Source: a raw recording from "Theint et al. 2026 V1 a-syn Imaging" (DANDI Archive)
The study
Thy1-jRGECO1a mice were injected in primary visual cortex (V1) with alpha-synuclein pre-formed fibrils, which seed aggregates in neurons, or a control solution, then imaged awake through a cranial window over the following months. The authors ask how cortical alpha-synuclein pathology affects spontaneous and visually evoked activity.

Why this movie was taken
It is one of many recordings, not chosen for what it shows, and may be uneventful. The awake, head-fixed mouse faced a black screen, 7 months after injection; the file does not say which injection it got. The field is in upper layers of V1. jRGECO1a, a red calcium indicator, brightens in neurons and their processes when they fire; aggregates are not reported. Left: fluorescence. Right: rise above each pixel's baseline (30th percentile in this clip), black 0% to white +62%; faint flickering grain is photon noise. The clip is 59.6 s of a longer recording: 150 frames about 0.4 s apart, each averaging 4 raw frames. Pixels are 1.1 µm. Frames were rigidly aligned and smoothed; motion in depth remains, and bleaching was not corrected. Contrast is fixed within this clip and set separately for other movies.

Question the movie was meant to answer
Which neurons or processes are active without a visual stimulus, how often, and is activity isolated or shared across the field?

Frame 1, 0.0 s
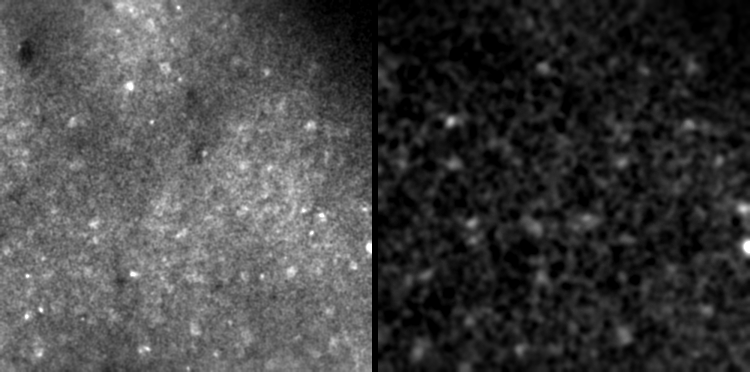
This is the upper cortex of V1 in an awake mouse, where jRGECO1a, under the Thy1 promoter, mainly labels excitatory pyramidal neurons. Their cell bodies sit in a felt of dendrites and axons, which gives the diffuse glow here. The rounded spots about 10-12 µm wide are the size of somata. The finer, very bright points could be processes cut across, or indicator trapped in lysosomes, which happens in these mouse lines (PMC6181368). Small dark gaps are likely vessels, which carry no indicator.

When a pyramidal neuron fires, voltage-gated channels admit calcium, the indicator binds it and brightens, and the signal fades as calcium is cleared. In Thy1-jRGECO1a mice the V1 signal halves within about 0.11-0.18 s after a visual response (PMC6181368), so a brief burst should be mostly gone one or two frames later. With only a black screen, firing should reflect recurrent cortical input and arousal more than patterned vision. Pre-formed fibrils can template misfolding of the neurons' own alpha-synuclein, a mainly presynaptic protein, which could alter transmission and excitability. Whether this mouse received them is unknown.

At this moment few cells are active. One soma-sized structure at the field's edge is strongly above baseline, with a weaker neighbour nearby and a few scattered spots slightly raised, while the neuropil is faintly raised over most of the field. Somatic activity therefore looks sparse and local, though one frame cannot show when these elevations began.

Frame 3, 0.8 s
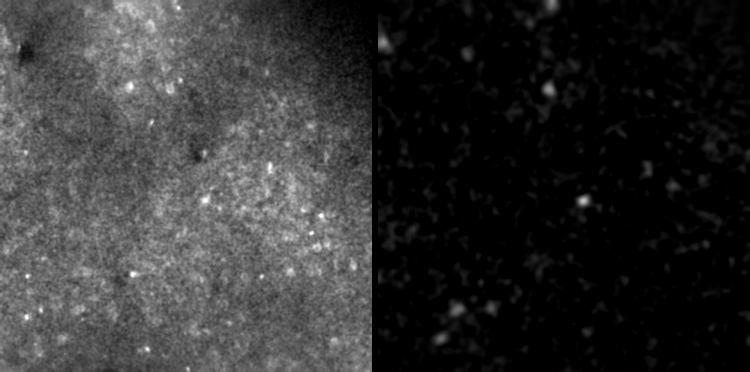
The pyramidal neuron at the field's edge is clearing calcium: its signal falls by about a third by 0.4 s and is nearly gone by 0.8 s, and its weaker neighbour fades too, as expected after a short burst of firing. Elevated signal then appears elsewhere. One soma in the upper part of the field brightens strongly at 0.4 s and is lost by 0.8 s, when a spot just below it, one near the middle of the field and a loose trio toward the lower edge stand out.

This looks like sparse, asynchronous firing in separate cells. The loss of a cell within one 0.4 s step needs no shift of focus, because the indicator in these mice is fast enough to do it. The fine bright points and vessel gaps stay in place with steady contrast, so the tissue does not appear to change plane.

The neuropil background falls by almost a tenth across the field, so there is no sign of a shared burst. The fixed bright points do not dim with it, which argues against bleaching or a drop in illumination. Reduced activity in axons and dendrites is the likelier cause.

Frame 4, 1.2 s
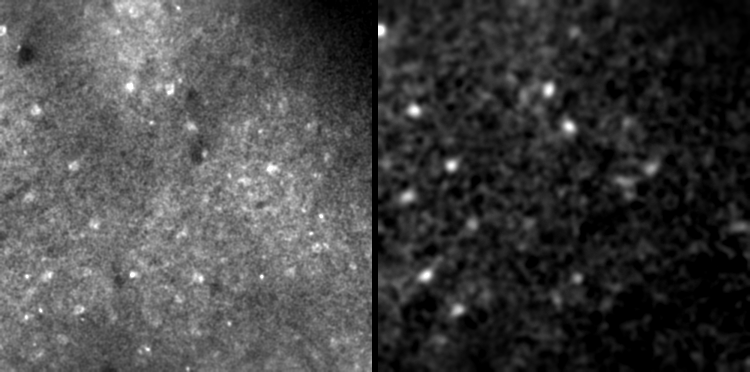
Several neurons across one half of the field now show raised calcium together, the first hint of shared rather than isolated activity. About half a dozen somata that were at or near baseline at 0.8 s rise 40-55% within one 0.4 s step. The upper cell already raised then brightens further, while the mid-field spot is lost and one of the lower trio, a neuron in the lower corner, strengthens. The neuropil rises by about a tenth over the same step, least toward the lower far side. A brief rise in recurrent or arousal-related input could drive axons, dendrites and a subset of pyramidal cells together like this.

A move into a layer richer in cell bodies is a poor rival. The fine bright points and the vessel gaps keep their positions and contrast through the step, whereas a real change of plane would replace them. Many somata in the same plane stay silent, so whatever input is shared reaches a subset of cells.

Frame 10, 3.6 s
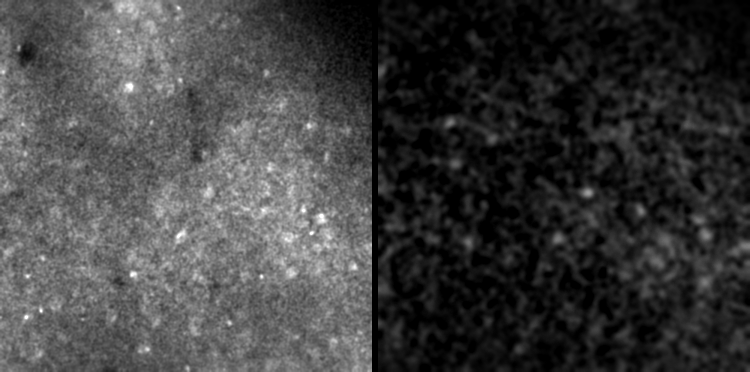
The shared episode ends, and the network returns to weak, scattered activity. At 1.6 s most of the group is still raised. The corner neuron has climbed to about 50%, and a soma in the lower middle, about 135 µm from it, has joined. By 2.0 s most are close to baseline, with one upper cell outlasting the rest and weaker tails in the corner and lower-middle neurons, and the neuropil falls too.

Most of these cells hold for two frames and then fall steeply. With an indicator that halves in under 0.2 s, that is what a burst lasting about 0.8 s and then stopping should look like. The fixed points and vessels stay unchanged, so a brief shared burst is the simplest reading, and the cells' separate onsets and tails argue against a single common artefact.

Afterwards, different somata rise weakly, mostly for a frame or two. One at 2.8 s is a ring, as expected of cytoplasmic indicator around a dark nucleus, so it is convincingly a cell body. The neuropil rises again at 2.8 s by about as much as at 1.2 s, this time without strong somata, then stays slightly raised on one side to 3.6 s.

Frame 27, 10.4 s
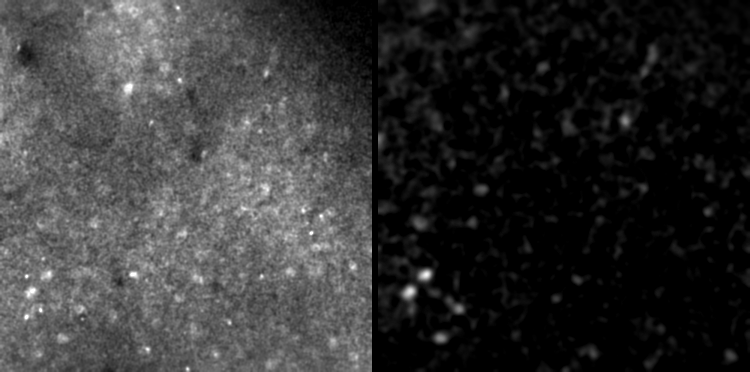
The network falls nearly silent, and then individual neurons, one dendrite and finally a local cluster become active. At 4.8-5.2 s almost nothing is raised and the neuropil dips. At 6.0 s a soma near the lower edge fires, and an elongated structure about 28 µm long near the upper edge lights up and stays visible to 6.8 s. Its straight shape suggests a stretch of dendrite or axon. Several somata follow at 6.8 s.

One upper neuron is active repeatedly: it is raised at 8.0-8.4 s, near baseline at 8.8 s, raised again at 9.2 s and strongest, at about 60%, at 9.6-10.0 s before falling steeply by 10.4 s. Such dips and recoveries point to separate bursts of spikes rather than one slow decay.

From 10.0 s a cluster in the lower corner builds. By 10.4 s four somata are raised, two of them strongly, and one is the corner neuron active at 1.2-2.0 s. The opposite side meanwhile has its dimmest neuropil. Shared local input could recruit such a group. Its growth over two frames, with the surrounding fixed points and vessels unchanged, makes a tilt of the tissue unlikely.

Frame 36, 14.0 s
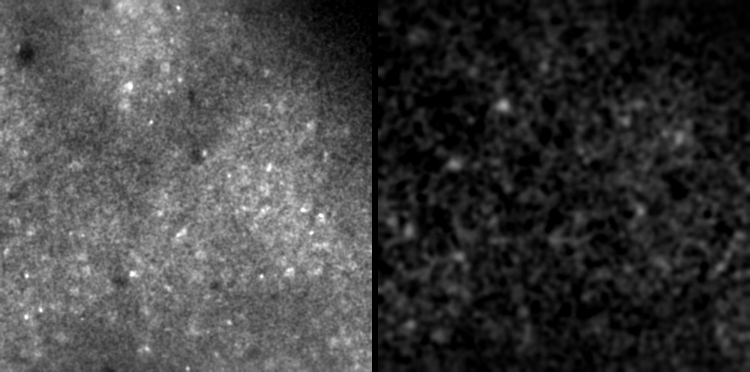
A small set of pyramidal neurons carries about two seconds of overlapping activity before the network falls silent and the neuropil recovers. The lower-middle soma is raised from 10.8 s, peaks at 12.0 s and is still strong at 12.4 s. The corner neuron peaks at 10.8 s, dips at 11.2 s and stays raised from 11.6 to 12.4 s. Because the indicator in these mice halves in under 0.2 s, such plateaus require continued spiking. These two cells also overlapped at 1.2-2.0 s, so their pairing has now recurred.

The other corner cells keep their own schedules. One strong at 10.0-10.8 s falls by 11.2 s and is bright again at 12.0 s, and its neighbour fades after 10.8 s. The upper neuron that fired at 9.6-10.0 s flashes again at 11.2 s. Repeated, partly overlapping firing fits this better than any common shift of the tissue.

By 12.8 s these cells are lost and the neuropil dips by about a tenth everywhere, the deepest fall so far, while the fixed points hold steady; a pause in shared input would do this. It recovers unevenly to a weak, widespread rise at 14.0 s without strong somata, perhaps input to axons and dendrites that brings few cell bodies to fire.

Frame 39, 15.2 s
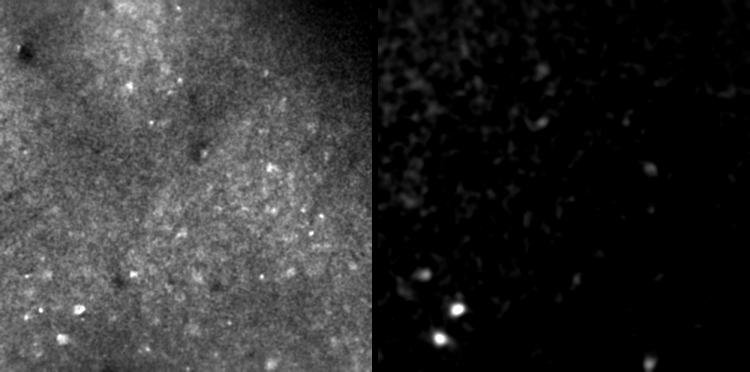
Two pyramidal neurons in the lower corner, about 37 µm apart, become the main source of activity while the surrounding neuropil falls. One rises to about 50% at 14.4 s and 80% by 15.2 s. Its neighbour, the corner neuron already active at 1.2-2.0 s and 10.4-12.4 s, joins at 14.8 s and also reaches 80% by 15.2 s. A soma at the lower edge, over 200 µm away, joins in the same frame, and a third corner cell is weakly raised. Repeated spikes adding calcium explain this staggered build-up, so the corner group has been recruited again, which suggests recurring drive to the same cells.

Near the upper edge, a close pair flashes at 14.4 s and is down to a faint trace by 14.8 s. A single brief burst in each would clear that fast with this indicator.

The diffuse rise peaks at 14.4 s and falls by about a tenth by 15.2 s, most on the side away from the active corner. These neurons strengthen as the neuropil falls, so their drive is not the field-wide signal. The fixed points and vessels do not change, so weaker input to that side is likelier than tilt.

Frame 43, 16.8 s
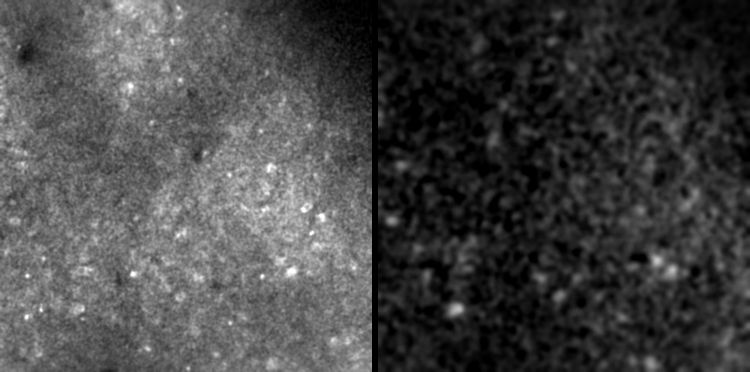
A widely spaced set of pyramidal neurons fires for a second or two, overlapping but peaking in turn. Both corner neurons are near 80% at 15.6 s and then separate: one halves by 16.0 s and is lost by 16.8 s, while its partner, the recurrent corner neuron, peaks at 16.0 s, is still at 65% at 16.4 s and falls to about a third above baseline by 16.8 s. The lower-edge soma peaks with it at 16.0 s. The lower-middle neuron joins at 15.6-16.0 s, and a ring-like neighbour about 30 µm from it climbs to its own peak at 16.4 s.

The corner and lower-middle neurons have now been active together in three episodes, over 130 µm apart. Recurrent connections or a shared input could produce that. Their different onsets and decays show that each cell still follows its own spiking, and no common movement of the tissue could raise some while lowering others.

At 16.8 s the cells fade as the neuropil brightens, most on the side that had been dark, and a close pair of somata appears there. The fixed points keep their contrast, so this looks like input shifting to a different population.

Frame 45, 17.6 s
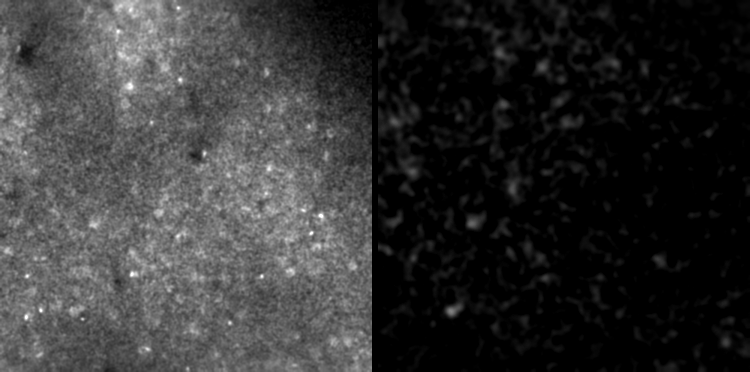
The field falls almost silent, ending the weak rise of 16.8 s. The close pair does not behave as a unit: one member weakens by 17.2 s while its neighbour stays strong, then fades by 17.6 s. That fits separate bursts with rapid calcium clearance. The recurrent corner neuron on the opposite side keeps a faint tail through 17.6 s, so it probably fires a few more spikes after its long burst.

Other spots stand out only at 17.2 s, the strongest in the lower corner on the pair's side. One frame is about as long as a brief burst lasts with this indicator, so these may be real but cannot be confirmed individually.

By 17.6 s the neuropil has dropped on the pair's side but keeps a slight signal on the other. This see-saw repeats the 15.2 s pattern in milder form. The fixed points and vessels hold steady through it, so it more likely reflects regional changes in input to axons and dendrites than tilt of the tissue.

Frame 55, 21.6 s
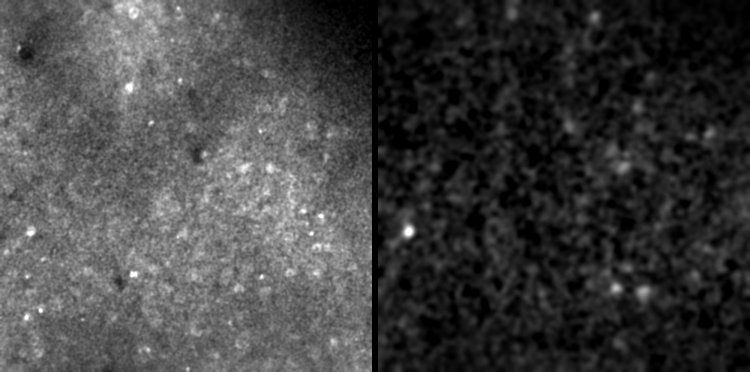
The network is almost silent, with one upper soma flashing at 18.0 s, and activity then returns as isolated neurons before a weak, widespread rise. A compact soma flashes at 19.6 s and is at baseline by 20.0 s, when the neuropil dips across the whole field. It sits at a bright point visible throughout, as a cell body containing a fixed fluorescent deposit would, and so fast a loss suits a short burst with this indicator. Different sites then stand out from 20.4 to 21.2 s, two of them at the field's edge, with no sign of spread between neighbours.

By 21.6 s a neuron near one side is the strongest signal. The same cell was weakly raised at 19.6 s and quiet between, so it has probably fired twice. Two somata are also raised together in the opposite lower part.

The neuropil now rises by about 4% over most of the field, as shared weak input would cause. The fixed points and vessels keep their place and contrast, so a return of the focal plane is unlikely to explain it.

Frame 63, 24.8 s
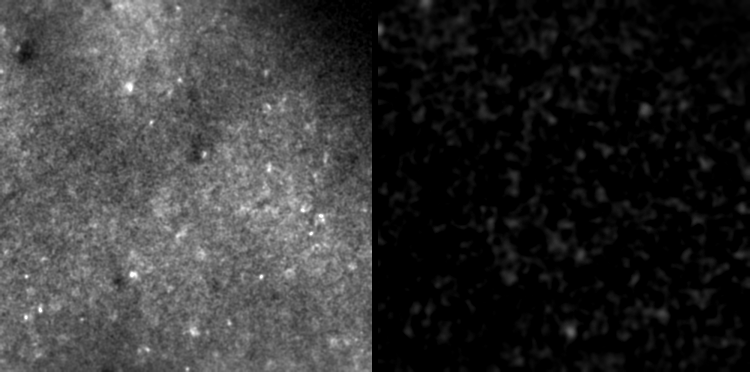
One pyramidal neuron near the side of the field is active repeatedly while the surrounding network stays sparse. The cell that was strong at 21.6 s falls by half at 22.0 s and further at 22.4 s, rises again at 22.8 s, peaks near 60% at 23.2 s, then fades through 24.0 s and is lost by 24.4 s. With an indicator this fast, the dip and recovery mean at least two bursts of spikes, the second lasting several frames.

Its activity is not shared. Another soma stands out with it at 22.8 s but is nearly gone by 23.2 s. On the opposite upper side, a ring-like soma flashes to about 60% at 24.4 s and leaves only a trace at 24.8 s, as a single brief burst would.

The two lower somata raised at 21.6 s are lost by 22.0 s as the neuropil signal shifts toward one upper corner. By 24.8 s the neuropil is low nearly everywhere. The tissue structure is unchanged through this quiet spell, so it reflects weaker activity rather than a move out of focus.

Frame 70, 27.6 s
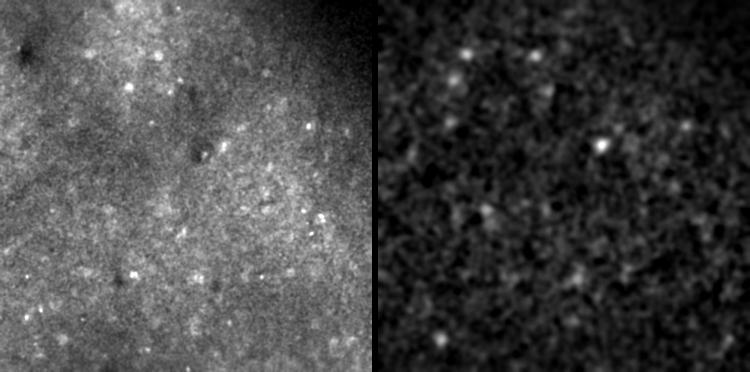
The network is near-silent for most of this interval, then a scattered group of neurons brightens together at 27.6 s. A few somata on one upper side stand out at 25.2 s along with a slight neuropil rise; one of them also fired at 1.2-2.0 and 18.0 s. Almost everything is dark by 25.6 s, and the neuropil stays about 6% below its usual level to 26.0 s. Fast clearance accounts for the cells, and a lull in shared input for the neuropil, because the fixed bright points do not dim with it. Two lower somata at 26.8 s and a different one at 27.2 s each last a single frame, so firing is plausible but unconfirmed.

At 27.6 s several somata in the upper half and a few lower down rise in one step with the neuropil, which gains about 6%. The strongest lies close to the mid-field vessel, but the vessel gap and the bright point at its rim look the same before and after, so a returning focal plane is a poor explanation. The cells are mostly different from those of the 1.2 s episode. A shared burst of input reaching a new subset of neurons fits best.

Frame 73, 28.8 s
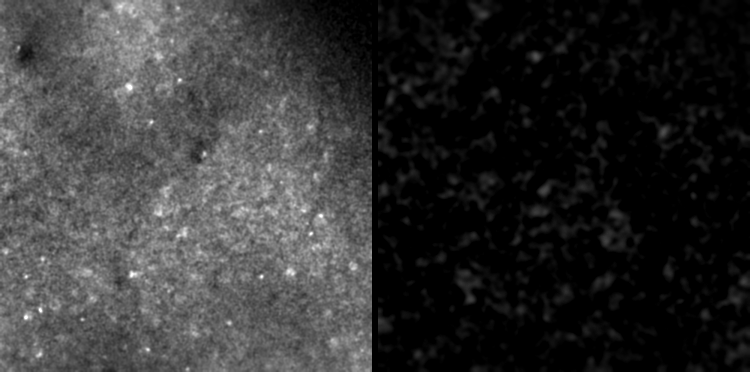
The group that brightened at 27.6 s breaks up quickly, and the network passes through a changing set of cells into near-silence. The neuron beside the mid-field vessel falls to less than half by 28.0 s and lower again at 28.4 s, and most of the upper somata drop with it, while the neuropil stays raised. That tail is what a single short burst should leave with an indicator that halves in under 0.2 s, so brief shared firing remains a good explanation.

Two cells fire for longer. The first neuron to rise in the 14.4-16.0 s corner pair stays raised from 27.6 to 28.4 s, and one at the side edge is raised at 28.0 and 28.4 s. Another soma left of centre peaks only at 28.0 s, and a close pair right of centre only at 28.4 s, so recruitment continues cell by cell after the common onset.

By 28.8 s these cells are lost and the neuropil has fallen by about a tenth from its peak, though the fixed points and vessels persist unchanged. Falling shared input is the likeliest cause.

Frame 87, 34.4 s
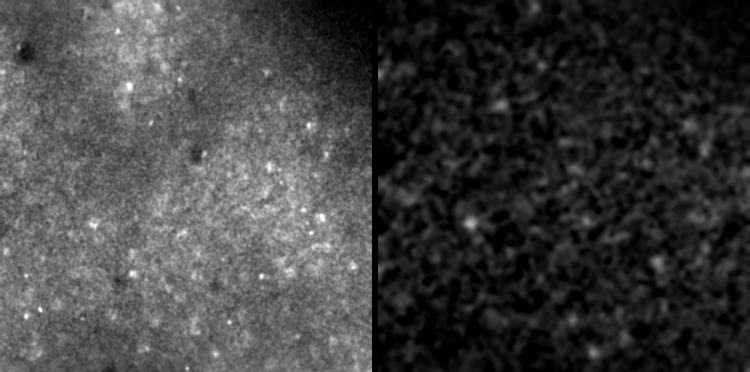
Isolated pyramidal neurons fire one or two at a time, several of them repeatedly, before a weak rise across most of the neuropil. An upper soma is raised at 29.6-30.0 s, flashes at 32.0 s and again, more strongly, at 33.2 s. The side neuron active at 21.6-24.0 s is raised at 30.4-30.8 s and strongly at 33.6 s. The single strongest event is a soma in the lower half that reaches about 70% at 31.2 s alone and is lost by 31.6 s. Between these events the field is nearly dark. Cells that return at the same sites while their neighbours stay silent are best explained by their own spiking.

At 33.6 s the side neuron coincides with a strong soma on the opposite side of mid-field, the one that flashed at 19.6 s, and a small cluster near that side's border. Most of this is gone by 34.4 s.

The neuropil is then raised almost evenly without strong somata, as at 14.0 s. Weak shared input to dendrites and axons would do this. The fixed points and vessels are unchanged, so recovery from tissue movement is unlikely.

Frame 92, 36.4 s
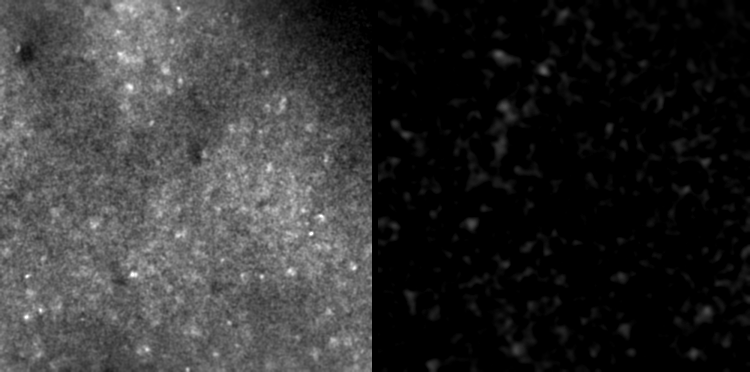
Pyramidal neurons in widely separated parts of the field fire together around 35.2 s, as the neuropil reaches one of its highest levels, about 7% above average. An upper soma and the lower-middle neuron are weakly raised at 34.8 s, peak near 50% at 35.2 s and leave weaker signals at 35.6 s. Several others peak with them, including one of the corner neurons, at about 60%. The coincidence with a field-wide neuropil rise suggests common input or arousal. Many other cells stay silent, including the recurrent corner neuron that usually accompanies the lower-middle one, so a different subset is recruited this time.

A lower pair instead begins at 35.6 s, strengthens at 36.0 s and is lost by 36.4 s. At 36.0 s an elongated structure about 28 µm long near the upper edge flashes. It is the same one that lit up at 6.0-6.8 s, which strengthens the case for a real dendrite or axon segment that is active repeatedly.

The neuropil drops first across most of the field, lingering beside the lower pair, then everywhere by 36.4 s. The background structure holds steady, so this is probably input subsiding region by region.

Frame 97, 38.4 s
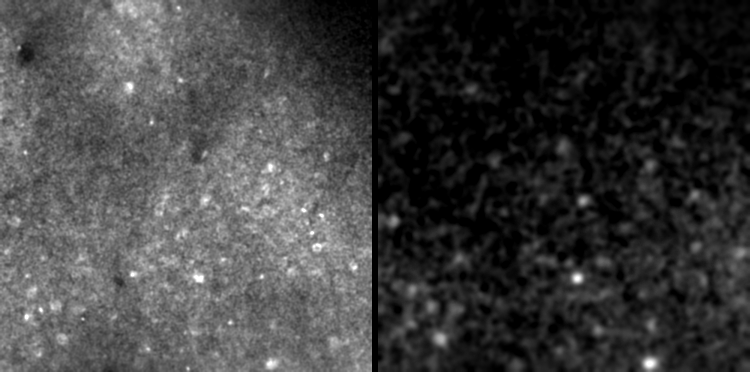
Three widely separated pyramidal neurons build up calcium over about a second, rising out of near-silence. The lower-middle neuron and the lower-edge soma are both raised by 37.6 s, hold through 38.0 s and are strongest at 38.4 s. The third, a corner neuron, fluctuates from 36.8 s onward with a peak at 37.6 s. With so fast an indicator, signals that last this long require continued spiking. All three were also active together around 15.6-16.0 s, so their overlap now recurs, which favours a shared input or recurrent connections, although correlation alone cannot show coupling.

Earlier, a corner group flashes at 36.8 s and is weak by 37.2 s, as brief bursts would be.

The neuropil favours one side at 36.8 s, falls to about 8% below average at 37.2 s, then by 38.4 s favours the lower part and opposite side. The three neurons begin rising while the neuropil is still low, so a field-wide input is not what starts them. The fixed points and vessels do not change, so the later regional rise probably reflects local input.

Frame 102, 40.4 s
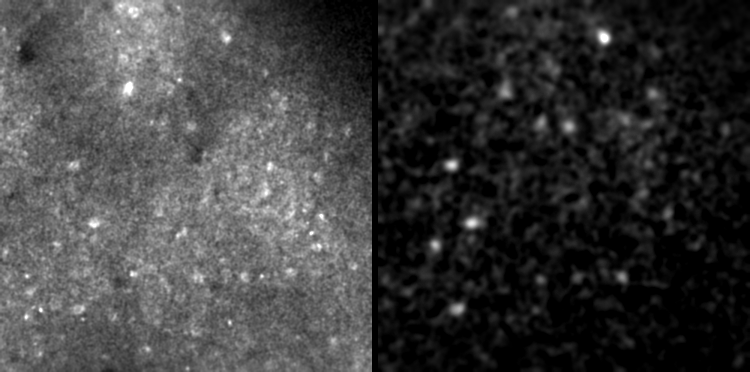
Many pyramidal neurons are active together around 38.8-39.2 s, then finish on separate schedules. The lower-middle soma peaks at 39.2 s and declines stepwise to a trace by 40.4 s, far slower than the indicator itself, so its spiking tapers off rather than stopping. A soma just below mid-field holds at about 50% from 38.8 to 40.0 s and then collapses within one frame, as firing that ends abruptly would. The recurrent corner neuron is raised from 38.8 s, peaks near 70% at 39.6 s and is still active at 40.4 s. The lower-edge partner halves at 38.8 s and is gone by 39.2 s.

Corner, lower-middle and lower-edge neurons have therefore overlapped again, as at 14.8-16.8 s, each with its own onset and end. At 38.8 s cells near two edges and in the upper half join them, so the recurring set sits inside a broader shared episode.

The neuropil is raised until 39.2 s and low at 40.0 s, then begins to recover as a new set of somata appears, the strongest near the upper edge at about 75%. Stable points and vessels make a change of focal plane unlikely.

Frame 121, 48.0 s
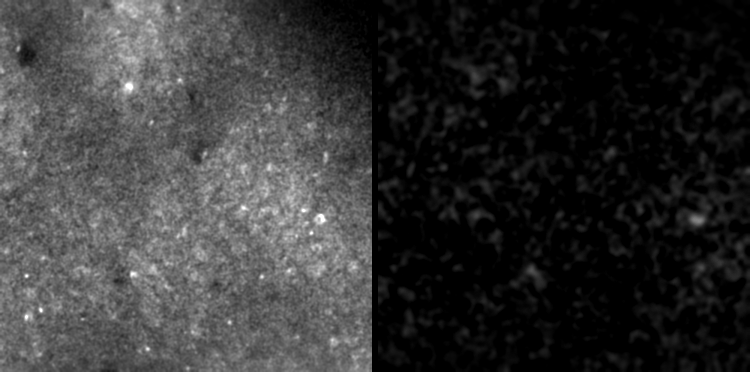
The network recruits some neurons twice, drifts through a weak diffuse rise, and then produces another widespread event at 46.0 s before falling quiet. Three neighbouring somata on one side, raised at 40.4 s, are lost by 41.6 s and raised again in the same places by 42.8 s. The strongest upper cell stays active to about 41.2 s and does not return. Some cells returning without others, in unchanged surroundings, points to recurrent or common input rather than a returning focal plane.

The neuropil is raised at 43.2 and 44.0 s, the second time without strong somata, as at 14.0 and 34.4 s. Its late rise argues against bleaching explaining the quiet spells.

At 46.0 s many somata rise in one step with the neuropil. The side neuron seen at 21.6 and 33.6 s reaches about 60%, and somata across the field join, including two near the opposite border that also accompanied it at 33.6 s. The side neuron and some partners fade over 46.4-46.8 s, and the neuropil falls to about 6% below average by 47.2 s. Shared input to a subset of cells is the likeliest cause. By 48.0 s the only clear somatic signal is one ring-like cell.

